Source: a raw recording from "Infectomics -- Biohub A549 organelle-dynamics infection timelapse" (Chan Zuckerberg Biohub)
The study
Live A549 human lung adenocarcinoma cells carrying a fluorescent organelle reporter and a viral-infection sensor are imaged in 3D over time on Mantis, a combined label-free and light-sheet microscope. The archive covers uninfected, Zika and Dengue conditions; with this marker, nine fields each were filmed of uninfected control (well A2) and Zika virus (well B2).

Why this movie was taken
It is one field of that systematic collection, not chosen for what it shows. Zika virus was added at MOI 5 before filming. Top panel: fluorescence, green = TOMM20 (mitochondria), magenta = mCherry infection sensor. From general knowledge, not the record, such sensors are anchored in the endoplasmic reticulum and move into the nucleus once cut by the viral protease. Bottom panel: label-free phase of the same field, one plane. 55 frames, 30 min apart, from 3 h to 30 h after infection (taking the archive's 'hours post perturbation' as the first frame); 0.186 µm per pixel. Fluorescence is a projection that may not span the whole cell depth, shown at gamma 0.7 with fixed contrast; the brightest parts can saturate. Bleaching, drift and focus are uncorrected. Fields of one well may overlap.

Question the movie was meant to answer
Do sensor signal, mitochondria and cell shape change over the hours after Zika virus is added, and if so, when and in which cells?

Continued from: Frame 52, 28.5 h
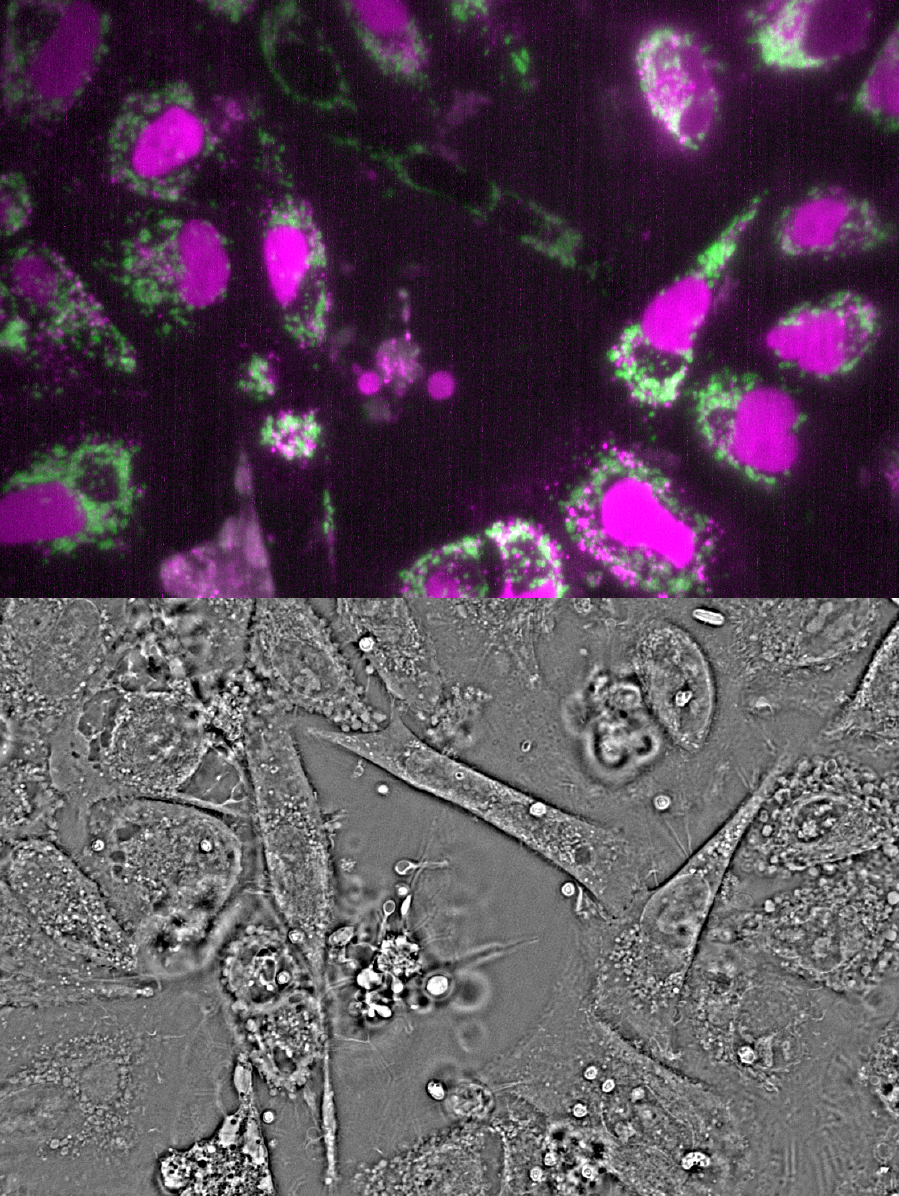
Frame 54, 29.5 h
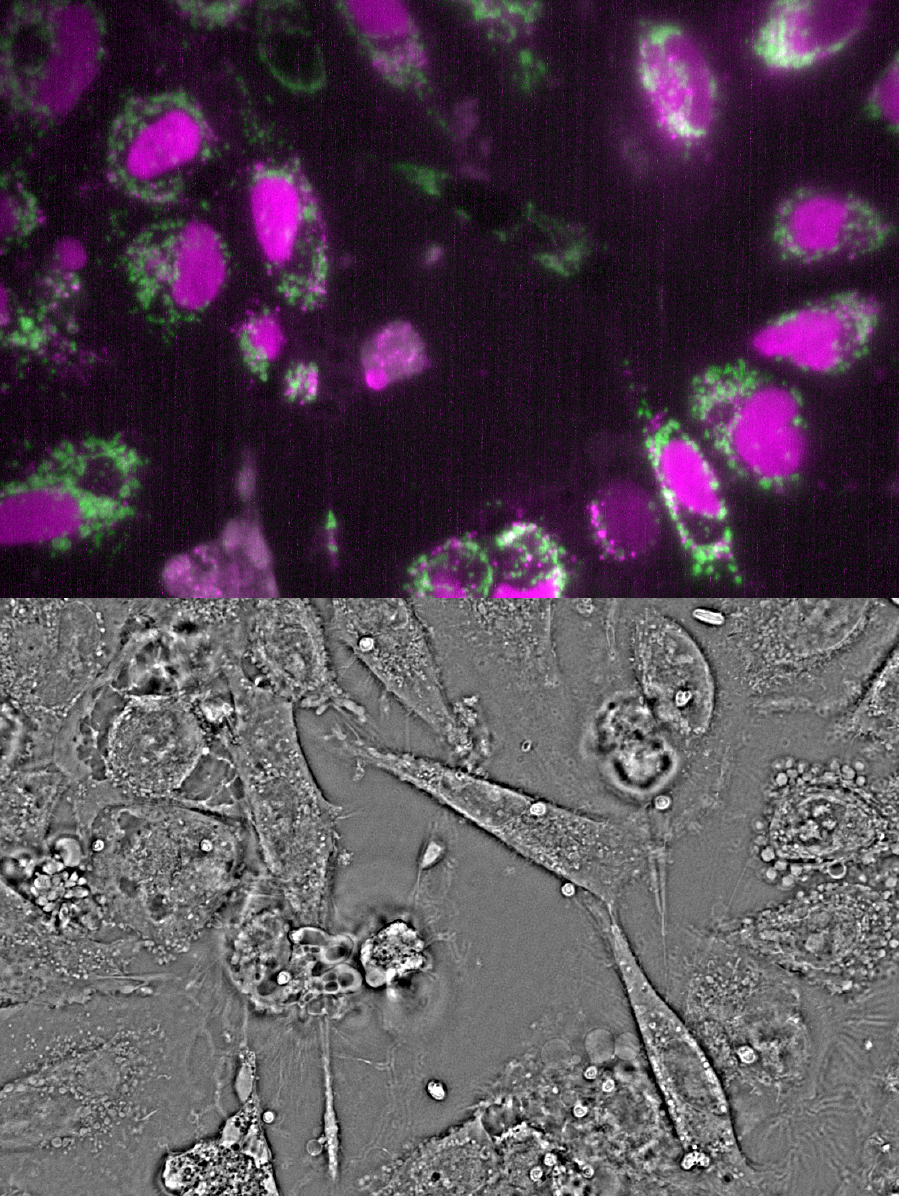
The large cell with the brightest nucleus has now died, ending its long survival. It was still spread at 28.5 h, then by 29.0 h had contracted into a blebbing body with its nucleus still packed with mCherry. By 29.5 h only a dim, smooth, round mCherry body remained, with most TOMM20 gone and puncta along one side. Contraction thus came before loss of nuclear sensor, consistent with apoptotic blebbing followed by rupture and leakage, though lifting out of the imaged depth could add to the dimming. Its nuclear sensor had exceeded cytoplasm since about 10 h, so death followed some 19 h later.

The elongated neighbour shortened toward the dying cell, then stretched as a spindle into the vacated ground, so it still adheres and moves despite a bright nucleus. At far left, a cell still spread at 29.0 h has collapsed into blebs.

Among the spindle-cell remnants, the lower ball broke open into large blebs by 29.5 h and its TOMM20 shrank. Beside the mitochondrial cap of the upper one, a compact mCherry body has come back into view, so that nucleus had moved out of depth at least in part; it had not simply leaked its sensor.

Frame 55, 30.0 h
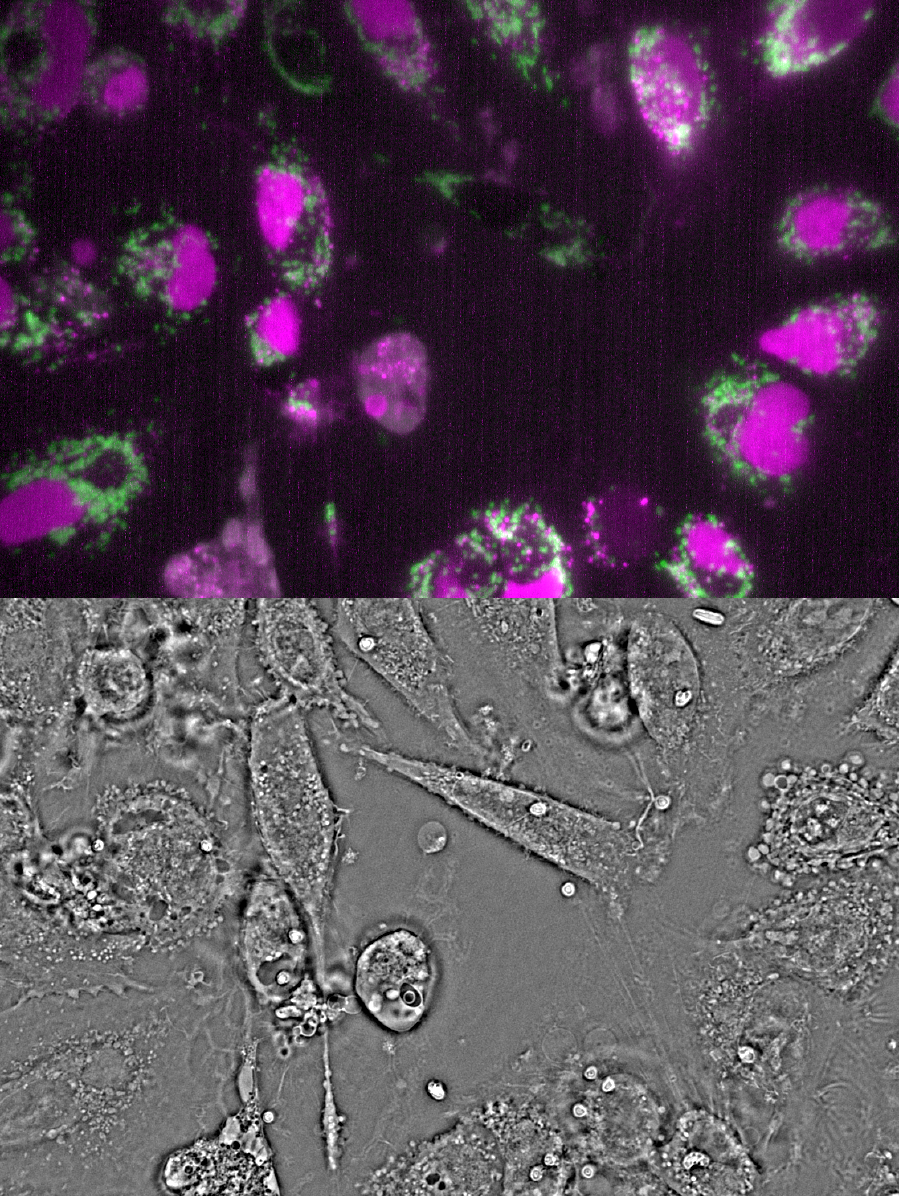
The collapse has reached another cell as filming ends at 30 h. The upper-left cell above the vacuole-ringed one has become a small round body with a smaller, dimmer mCherry core and almost no TOMM20. The vacuole-ringed cell below it is drawn in at its margins but keeps its mitochondria and an mCherry-filled nucleus, so it outlasted its neighbour. The cell between them and the gap has narrowed into a spindle, perhaps because it lost that attachment.

Right of the gap, the elongated cell has abruptly withdrawn its long process, parting from the sensor-poor cell. It is now compact with a bright nucleus and intact TOMM20, so this could be retraction or early death. The round remnant in the gap swelled and smoothed as its mCherry spread, consistent with secondary necrosis.

Among the spindle-cell remnants, the upper nucleus is larger and brighter again and still capped by TOMM20, so it keeps its sensor.

Overall, nuclear mCherry rose hours before several collapses, and mitochondria became dotted in many cells, but survivors remain. In two uninfected fields, nuclei stay darker than cytoplasm, mitochondria stay elongated and no wave of collapse occurs over the same hours. That makes infection the best explanation for the set of changes, although no viral product was stained in these cells.

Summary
Zika virus RNA is translated at the ER, where viral protease helps cut the polyprotein; a sensor freed by that protease would gather mCherry in the nucleus. From 3 to 9.5 h, A549 cells crawled and kept threadlike mitochondria, and one divided by 7.0 h. Further divisions followed at 10.5–11 h, 18.0–18.5 h, probably 20–21 h, and 23.0 h. In the large cell below the vacuolated one, nuclear mCherry began climbing at about 6.5 h, passed cytoplasm at about 10 h and was twice as bright by 14 h. The vacuolated, elongated and migrating cells crossed by about 12 h and the cell left of the gap at about 13 h; most sensor-bearing nuclei were filled by 21 h. Deaths began at 14.5–15.5 h and continued to 30 h. Cells contracted and blebbed, and many then lost nuclear mCherry, resembling apoptosis followed by rupture, although at least one nucleus only left the imaged depth for a while. Mitochondria became dotted in many cells before collapse, including the migrating cell (dots by 17.5 h, death by 27.0 h). The brightest-nucleus cell survived until 29.0 h.

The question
Largely answered for this field. All three features change, and not in two uninfected fields examined over the same hours. There, nuclei stayed at a median of about 0.3–0.5 of surrounding mCherry and almost none exceeded it, whereas here and in a second Zika field many did from 12–15 h onward. TOMM20 objects shortened (median length-to-width from about 2.0 to 1.65 in both Zika fields; only to about 1.9 in the controls), from about 15–18 h. Focus and bleaching affect this measure, but the controls share them. Cell shape fails from 14.5 h, with notable collapses at 17.5, 22.5, 27.0 and 29.0 h. Nuclear mCherry came before death, but the lag varied: roughly 6–8 h in the elongated cell, 12 h in the vacuolated cell and 19 h in the large cell, while the cell left of the gap was still alive at 30 h. This agrees with a similar Zika sensor in A549 cells, which entered nuclei at about 8–12.5 h, with more than half of the cells dying within 16 h after that [PMC5850402]. Sensor-poor daughters stayed dark. The sensor-rich upper-right cell divided with little nuclear signal; one daughter's nucleus stayed dark to 30 h, and the other became too overlain to judge. Infection is the best explanation. Control and infected cells came from one well each, and no viral product was stained.

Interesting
1. Mitochondria surround a rounded, TOMM20-poor, granular zone beside the nucleus in the migrating cell (by 19 h until its death) and in the far-left cell (25–30 h). Similar rings appear in another Zika field and were not seen in the control frames viewed. In other A549 work, Zika replication vesicles and altered ER cluster on one side of the nucleus in an aggresome-like mass that delays death [PMC13288479]. Fairly sure of the pattern, unsure of the cause. Test: SEC61 imaging, NS3, dsRNA and vimentin staining, or correlative electron microscopy.

2. Sensor-poor daughters stay alive with dark nuclei. Sensor-poor cells also occur in a control field, so low sensor is probably a property of the cell line. They could be uninfected, resistant, or infected but unreported. Test: stain viral envelope protein or RNA in the same cells after filming.

3. Blebbing does not always mean prompt death. The spindle cell lost its blebs by 5.5 h and lived until 17.5 h, and a right-edge cell appears blebbed from about 24 to 30 h while keeping its nucleus and mitochondria. Cortical detachment may be sublethal. Fairly sure. Test: caspase-3 and membrane-permeability reporters, with ROCK inhibition.

